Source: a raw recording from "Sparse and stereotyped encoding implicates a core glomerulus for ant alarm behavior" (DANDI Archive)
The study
The authors image odour-evoked calcium responses in the antennal lobe, the brain's first smell centre, of living clonal raider ants (Ooceraea biroi). They ask how alarm pheromones are represented across its glomeruli and how alike this is between individuals.

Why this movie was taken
It is one of many recordings, from the unilateral alarm pheromone set, made to compare odours, concentrations and ants; it was not picked for what it shows. A worker 92-99 days into adulthood expresses GCaMP6s in olfactory sensory neurons, whose axons end in the glomeruli (brighter when calcium rises). The alarm pheromone 4-methyl-3-heptanol (12%) is given from 2.3 to 7.3 s. Two-photon imaging of the right lobe; up is lateral, right is anterior, though the picture may be rotated or mirrored. Left panel: fluorescence, dim planes brightened. Right panel: largest rise over the first two volumes, black 0% or less to white +150%; falls are not shown. Each is a maximum projection of 8 planes, 35-140 µm deep, so depth is lost. 40 frames, about 1.2 s apart, 0-47.18 s; 0.385 µm per pixel. Sideways shifts were corrected; depth drift and bleaching were not, and movement can cause speckle, patches or bright edges at right.

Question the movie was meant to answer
Does fluorescence in the antennal lobe change when this odour is given and, if so, where, when and for how long?

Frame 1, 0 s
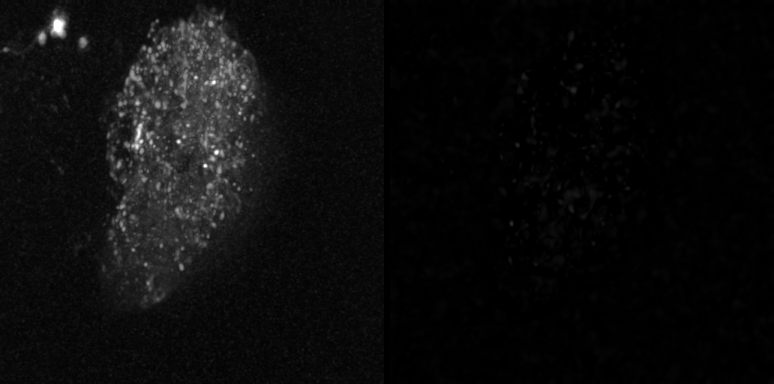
The ant's olfactory sensory neurons send their axons from the antenna into this oval antennal lobe, where they end in glomeruli, small knots of neuropil. In insects generally, neurons carrying the same odorant receptor converge on the same glomerulus, so an odour becomes a spatial pattern of active glomeruli. There the axons synapse onto projection neurons, which carry the signal to higher brain centres, and local interneurons, which shape it. Clonal raider ants have about 500 glomeruli. Because GCaMP6s is in the sensory neurons, the signal reports calcium in their axons and terminals, the input to the lobe rather than its output. The alarm pheromone, due at 2.3 s, will test whether its receptors feed few glomeruli or many.

For now the lobe is at rest. Resting GCaMP6s fluorescence outlines it as dense bright puncta, probably axon swellings and terminals, over a dimmer haze; stacked planes hide most glomerular borders. The bright spots and thin process outside the lobe look like labelled cell bodies with a neurite, but their identity is uncertain. No glomerulus stands out in the change map, which shows only faint scattered flecks. This volume is half of its own baseline, so near-darkness is expected and cannot exclude steady spontaneous firing.

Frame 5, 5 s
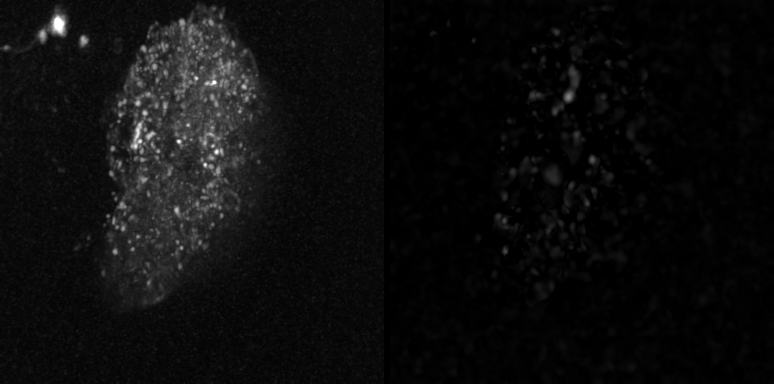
The alarm pheromone has probably switched on a small set of sensory neuron terminals. One compact, elongated site in the nominally lateral part of the lobe, about 5 by 16 µm and dark in the two volumes before the odour, lights up in the volume starting at about 2.4 s, brightens by 4 s, then dims to about half by 5 s although the odour is still on. In insects generally, odorant binding opens receptor-Orco cation channels, spikes travel down the axons and calcium enters the terminals. The confined shape suits one glomerulus or two neighbours, since one end is brighter than the other. The timing fits the odour, and the same terminals brighten in raw fluorescence while the resting puncta hold their pattern, so movement is unlikely to have made this rise. In another recording of this ant with the same odour, however, the matching place stays almost dark, so the link is not yet replicated.

The early dimming could reflect receptor adaptation or inhibition of the terminals by local interneurons; fine speckle spreads by 5 s, but the presumed cell bodies outside the lobe stay all but dark, so any tissue shift is small. At 5 s a fainter patch appears just posterior to the first site. In two other recordings of this ant, this odour and another alarm pheromone strongly light the same place, so it may be a second, weakly seen response. A weaker rounded patch in mid-lobe also grows, but it was faintly visible before the odour, so I leave it open.

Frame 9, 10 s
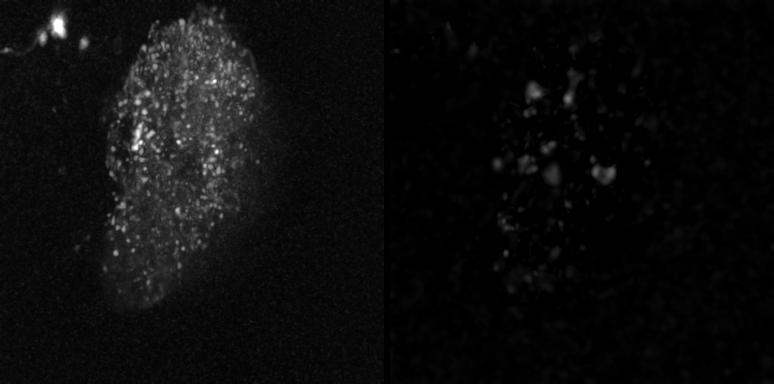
The first-responding terminals hold raised calcium through the odour instead of switching off at once: the elongated lateral site stays lit to 7 s, weakens to about half by 8 s, and looks brighter again at 10 s, over 2 s after the odour ended. Its raw fluorescence keeps falling to 8 s and regains little at 10 s, so adaptation or inhibition was at most partial and the late rebound may owe something to the speckle around it. Slow GCaMP6s decay or lingering odour could explain part of this tail.

More striking is what comes after offset. A compact mid-lobe spot has been lit, unevenly, since 4 s, but a cup-shaped site on the nominally anterior side becomes clear only at 8 s and strengthens by 10 s. In another recording of this ant with the same odour, a cup of the same shape lights up in the same place from about 10 s, and none forms there after a different alarm pheromone. A delayed response to this odour is therefore likelier than spontaneous activity. Moth receptor neurons can also show sustained activity that begins after the odour ends (PMC11449909); release from inhibition is another possibility.

At 10 s several other patches appear together. One lies just posterior to the first site, where other alarm pheromone trials of this ant light strongly, so it may be odour-driven too. For the rest, depth movement is a real rival, because a one-volume flash at the presumed cell bodies at 7 s suggests the tissue shifted. The rounded mid-lobe patch fades at 8 s and returns, so its link to the odour stays uncertain.

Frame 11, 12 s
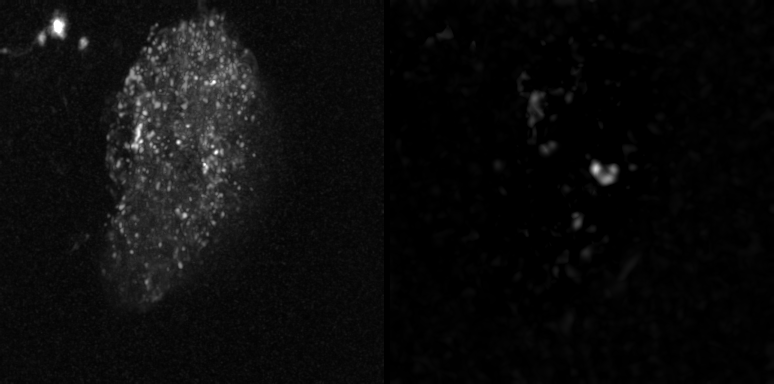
The terminals at the cup-shaped anterior site are still gaining calcium about 5 s after the odour ended: they brighten at each volume from 10 to 12 s and stay in place while their surroundings flicker. Such a compact, steady climb, about 12 µm across, suggests one glomerulus, or a few adjoining ones, being driven or released from inhibition. The cup shape may reflect axons ending around a glomerulus's rim, as in some other insects. In another recording of this ant with the same odour, the cup also climbs to a peak at about 13 s, so this late time course is probably part of the ant's response to the pheromone rather than chance firing.

Meanwhile the first-responding lateral terminals are clearing their calcium, dimming at 11 s to a faint remnant by 12 s. The two sites moving in opposite directions argues against one lobe-wide drift, though local movement remains possible.

Most of the patches that appeared together at 10 s, including the rounded mid-lobe one, largely disappear within one volume. That is quick for GCaMP6s, so small depth movement probably contributed to them. A streaky patch at 12 s covers the place just posterior to the first site that was lit at 10 s, so that site is flickering rather than new; a faint paired spot in mid-lobe also returns. A small medial spot at 12 s needs to persist before it counts.

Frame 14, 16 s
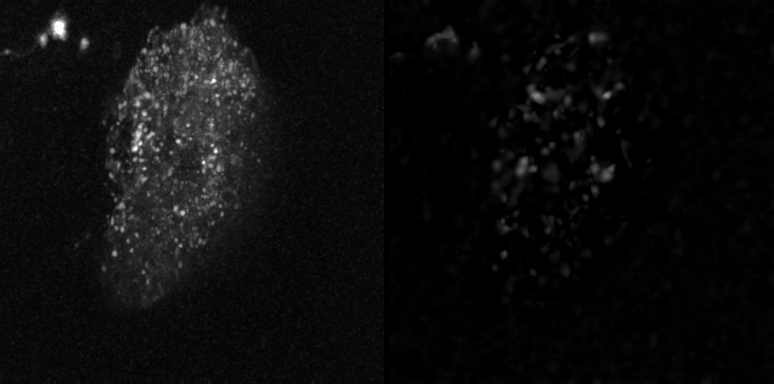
The terminals at the cup-shaped anterior site have passed their peak and appear to be losing calcium. After their brightest volume at 12 s they dim at each step to 16 s while staying in place, which fits firing easing off plus slow GCaMP6s decay. The resting puncta change pattern over the same volumes, however, so part of the dimming could be the glomerulus leaving the imaged planes. The rise and peak resemble one transient in a single glomerulus or a few neighbours, and their recurrence in another same-odour recording of this ant favours a delayed odour response.

Elsewhere the lobe is probably shifting in depth. Fine speckle spreads across it from 13 s, the presumed cell bodies and their process brighten along their edges, and bright puncta near the posterior margin change pattern. Within this speckle, a posterior cluster grows from 13 to 16 s. The patch just posterior to the first-responding site, already lit at 10 and 12 s, sharpens at 15 s and peaks at 16 s. Its timing matches the movement, but other alarm pheromone recordings of this ant light exactly this place during the odour, so a weak odour response seen through unstable planes is a fair reading. The posterior cluster I leave open. The medial spot seen at 12 s does not last and drops out.

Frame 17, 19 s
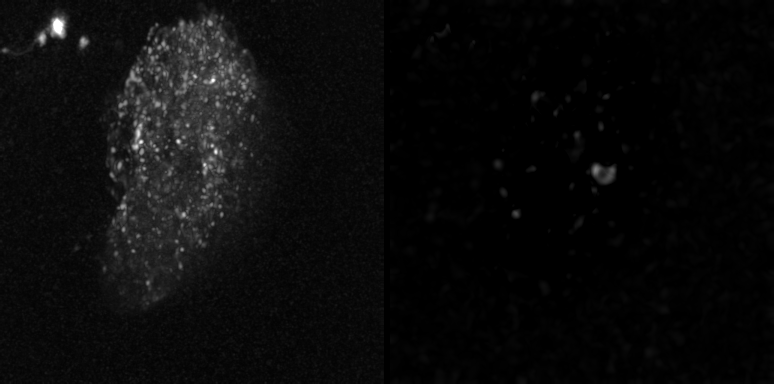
The terminals at the cup-shaped anterior site are still holding raised calcium, about 12 s after the odour ended, while almost everything around them goes quiet. The speckle persists through 17 and 18 s and then collapses within one volume. At 19 s the cup stands nearly alone, in its old place, with a brighter rim around a dimmer centre. That fits axons ending around the edge of one glomerulus, though a projection can't prove it.

The posterior cluster, already weaker at 18 s, and the rounded mid-lobe patch vanish in that collapse. The edge signal at the presumed cell bodies goes at the same moment and the resting puncta regain most of their earlier pattern. Such a joint, abrupt change is faster than GCaMP6s usually decays, so the tissue probably moved back toward its baseline depth, and I read those two patches mainly as movement. The lateral patch behaves differently: it fades at 17 s and is mostly gone by 18 s, before the collapse, so I can't assign it to movement alone.

The cup no longer dims steadily and is slightly brighter than at 16 to 18 s, so the decline I described to 16 s was probably partly movement. Continued firing seems likelier than dye decay alone, as the end of a delayed response to the pheromone.

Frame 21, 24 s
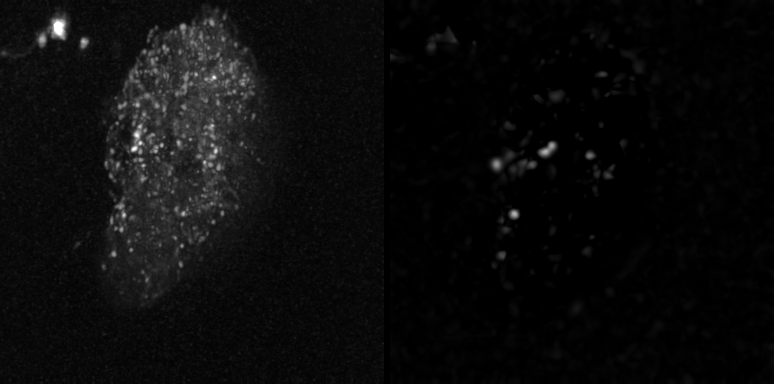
The terminals at the cup-shaped anterior site keep their calcium raised until 23 s, nearly 16 s after the odour ended, then seem to lose most of it in one volume, leaving only fragments at 24 s. At 19 to 22 s the rest of the lobe is nearly still and the cup holds its level, which favours sustained firing over dye decay. Its sudden loss is too fast for GCaMP6s to report as firing that simply stopped. It coincides with returning speckle, rearranged resting puncta and signal at the presumed cell bodies, so the glomerulus probably shifted relative to the imaged planes. In another same-odour recording of this ant the cup fades gradually over these seconds, which also suggests that the abrupt loss here is movement.

A paired mid-lobe site reappears at 22 s, before the speckle spreads, and brightens through 24 s; it had shown faintly at 10 s and again from 12 to 18 s. Two small posterior spots, first faintly visible at about 10 and 17 s, strengthen too. Their earlier appearances came mostly with tissue shifts, and the strongest gain now comes with another one, so depth movement bringing bright axon swellings into the planes is likelier than firing, although spontaneous activity remains possible.

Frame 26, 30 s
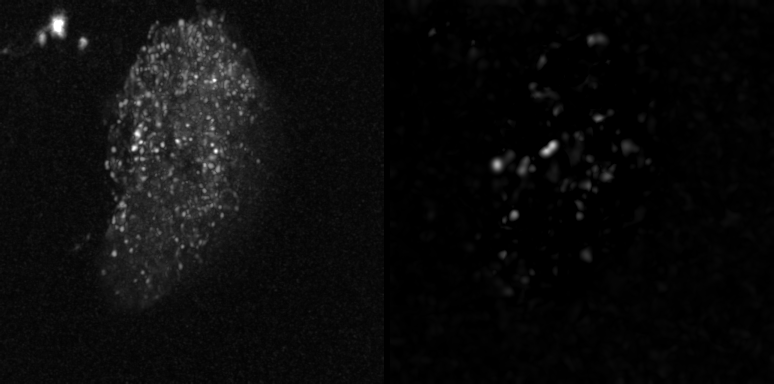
A few terminals at three compact sites hold a raised signal through the whole interval, now more than 20 s after the odour ended. The paired mid-lobe site stays bright from 24 to 30 s, the rounded posterior spot barely changes, and the more medial posterior one flickers but remains. They persist even at 29 s, when signal around the presumed cell bodies is nearly gone, so the brief movements seen at 27 s cannot explain them. A lasting depth shift can: the resting puncta took on a new pattern at 24 s and have not regained their earlier one. The two posterior spots are only 3 to 4 µm across, closer to single axon swellings than to whole glomeruli. Steady spontaneous firing remains possible, but neither reading suggests a direct odour response.

The cup-shaped anterior site does not recover, even in the quieter volumes; only scattered fragments lie on that side. The lasting change of pattern makes displacement out of the imaged planes the likeliest reason, though its axons may also have stopped firing. The first-responding lateral terminals show no renewed response, and the speckle returning at 30 s is probably movement again.

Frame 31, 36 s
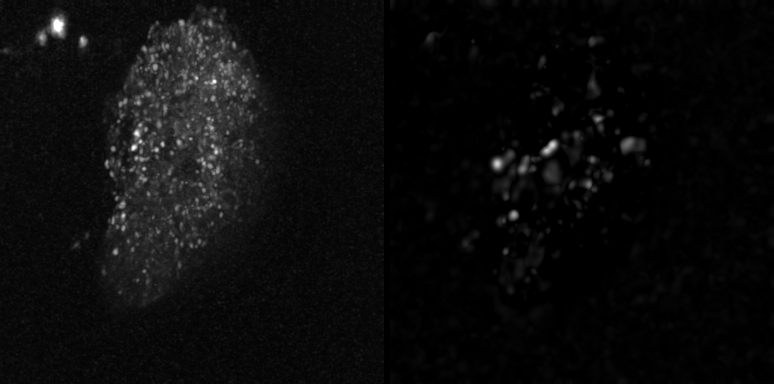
Terminals at a compact site on the anterior side of the lobe gain signal: faint at 30 s, they brighten through 33 s, then level off as two adjoining lobes until 36 s. The site keeps its place through a probable movement at 33 s, when the process beside the presumed cell bodies flashes, so firing in one or two glomeruli is plausible. A slow, lasting depth shift could do the same. It lies about 15 µm from the cup, farther lateral and anterior, so it is a different site and the cup has not recovered. Starting over 20 s after the odour, it is unlikely to be a direct response.

The paired mid-lobe and rounded posterior sites stay raised. The more medial posterior spot peaks at 33 s and dims by 36 s, so the three are not simply moving together. The rounded mid-lobe patch vanishes at 33 s and is back by 35 s, which supports reading it as movement. A small lateral patch at 35 to 36 s and the posterior haze at 36 s are too new to judge.

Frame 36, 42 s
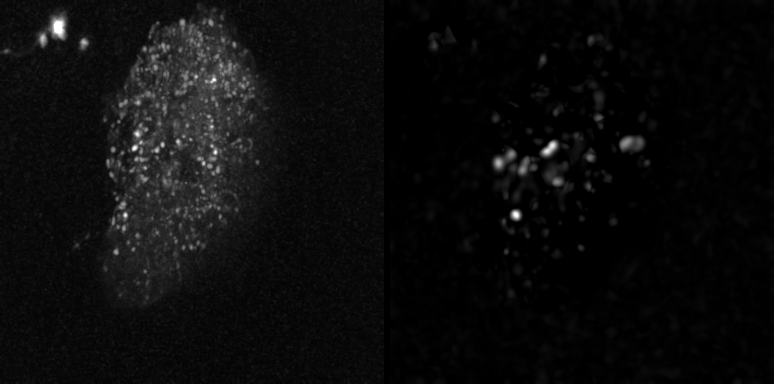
Terminals at four compact sites still hold a raised signal about 35 s after the odour ended, and no new sustained site joins them. At 38 s the surrounding speckle collapses, taking the small lateral patch and most of the posterior haze with it, so those were probably movement. The paired mid-lobe site and the two-lobed anterior site barely change, while the more medial posterior spot brightens to its strongest at 41 to 42 s and the rounded posterior spot dims over those same two volumes. Such opposite changes would fit independent spontaneous firing in separate glomeruli, but they coincide with returning speckle and a flash at the presumed cell bodies and their process at 41 s, so uneven depth movement is as likely.

The rounded mid-lobe patch persists through the quiet volumes at 38 and 39 s, then weakens as the speckle returns. Brief movement alone therefore doesn't explain it, as I had suggested; a lasting depth shift or sustained calcium remains possible.

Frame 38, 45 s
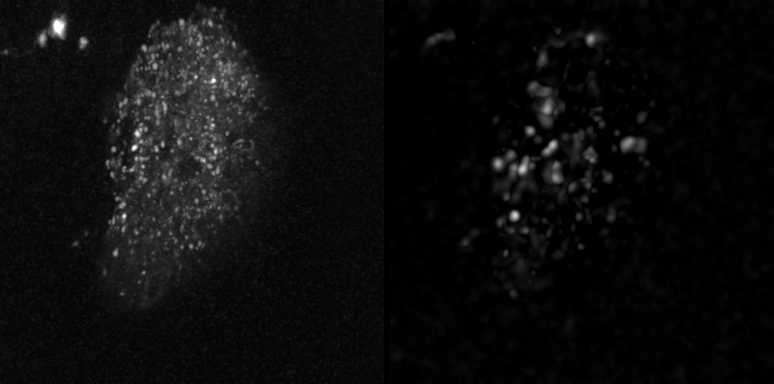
The lobe is probably shifting in depth again, rather than its sensory neurons starting a broad late response. Fine speckle spreads at 44 s and thickens by 45 s, while the process beside the presumed cell bodies lights up and signal appears at the lateral tip, posterior margin and medial end. Within this, a cluster of patches in the lateral half grows from faint traces at 44 s to a clear signal at 45 s. It is glomerulus-sized, so spontaneous firing is possible, but its timing matches the movement, and 38 s after the odour it is unlikely to be a direct response.

The four compact sites remain. The two-lobed anterior site holds nearly steady, while the paired mid-lobe site loses more than a third of its signal and the more medial posterior spot about a quarter as their surroundings brighten. Such an opposite change with the speckle fits a shift moving some axon swellings out of the planes and others in, though sustained calcium could underlie part of their persistence. The rounded mid-lobe patch strengthens with the speckle this time, so its cause stays open.

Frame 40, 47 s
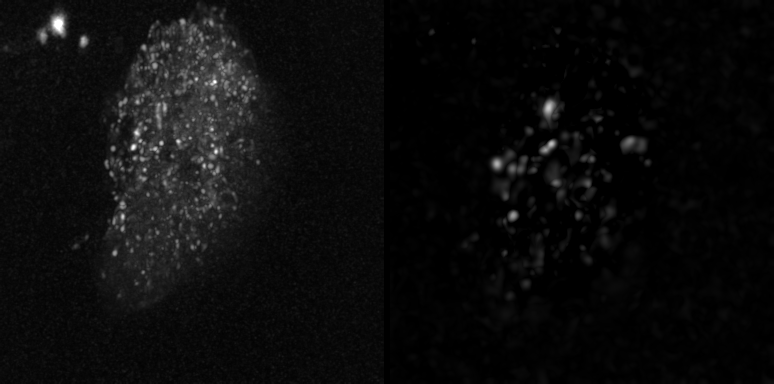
Terminals at the core of the lateral cluster may be firing after all: the core brightens to 46 s and stays bright at 47 s, while the patches around it fade and disappear. It also gains raw fluorescence. Signal at the lateral tip and along the process beside the presumed cell bodies fades and is gone by 47 s, so the tissue is probably settling back. My movement reading at 45 s fits those outer patches better than this compact core, which suits one spontaneously active glomerulus, though a local depth shift could remain. The core lies about 8 to 10 µm from the first-responding site, which stays dark, so it is probably not the same terminals; nearly 40 s after the odour, a direct response is unlikely.

The four compact sites persist, the two-lobed anterior one dimming by about a quarter, while the rounded mid-lobe patch weakens with the movement.

Across the recording, the early lateral site is the only clear rise at odour onset, confined to perhaps one or two glomeruli, but it was not seen in another same-odour recording of this ant. The cup did recur there, with the same place, shape and delay, so its link to the odour is the better supported of the two.

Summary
Olfactory sensory neurons carry odour signals from the antenna into glomeruli of the antennal lobe. In insects generally, neurons sharing a receptor converge on the same glomerulus, so an odour becomes a spatial pattern. GCaMP6s here reports calcium in those axons and terminals, the lobe's input.

The lobe starts without a standout site. From about 2.4 s, as the pheromone arrives, terminals at one elongated lateral site gain calcium. They peak near 4 s, dim by 5 s, weaken further after the odour, and fade to a remnant by 12 s. Adaptation or inhibition may cause the early dimming. A patch just posterior to it is faint at 5 s and flickers from 10 to 17 s. A cup-shaped anterior site emerges at 8 s, peaks at 12 s and persists until 23 s, then drops abruptly as the resting puncta change pattern, so probably through movement. Paired mid-lobe and posterior sites, faint and intermittent from 10 to 18 s, stay raised from 22 to 24 s onward; a two-lobed anterior site, separate from the cup, joins at 30 to 33 s. A lateral core brightens at 45 to 47 s. Spreading speckle, often with signal at the presumed cell bodies, indicates repeated depth shifts, one of them lasting from 24 s.

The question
Yes, probably at a few confined sites. At onset, fluorescence rises at one lateral site, perhaps one or two glomeruli: the volumes from 2.4 to 4 s show the onset, those at 5 to 10 s a weaker sustained phase, and 11 to 12 s the decline, so the rise lasts roughly 8 to 9 s and outlives the odour. Another recording of this ant with the same odour did not light this place, so its link rests on timing alone. The cup-shaped site (8 to 23 s) did recur there, with the same place, shape and delay, and did not form in one recording with a different alarm pheromone; a delayed response is therefore likelier than spontaneous firing. The flickering lateral patch matches a place that both other recordings light strongly, so it may be a weak response. No broad activation appears at onset, in line with other work on this species, where alarm pheromones activate few glomeruli (PMC11265976). Sites that settle in after 20 s are unlikely to be direct responses. Depth movement, a short baseline, overlapping planes, hidden falls and a gradual dimming of the lobe by about 14% mean that weak, additional or inhibitory responses could be missed.

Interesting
1. The cup-shaped site gains calcium mainly after the odour ends, with a brighter rim, and does so again in a second recording. It could mean delayed or off-response firing, perhaps release from inhibition, with axons ending around a glomerulus's edge. Moth receptor neurons can also show sustained activity beginning after the stimulus (PMC11449909). Confidence is moderate to high for activity, moderate for the odour link, low for mechanism. Solvent trials and longer or shorter pulses would test whether it follows onset or offset; single planes with an anatomical stain would test the rim.

2. Several compact sites stay raised for 15 to 25 s, to the end. Some are only 3 to 4 µm across and settle in when the resting puncta change pattern, so a lasting depth shift is the likelier reading, with spontaneous firing still possible. Confidence is low to moderate. Odour-free recordings with a calcium-insensitive red label in the same axons would separate the two.

3. The late lateral core also brightens in raw fluorescence at 47 s. It lies about 8 to 10 µm from the early site, which stays dark, so a neighbouring glomerulus may fire without odour. Confidence is low to moderate for activity, low for identity. Per-plane registration to an atlas and long post-odour recordings would test this.

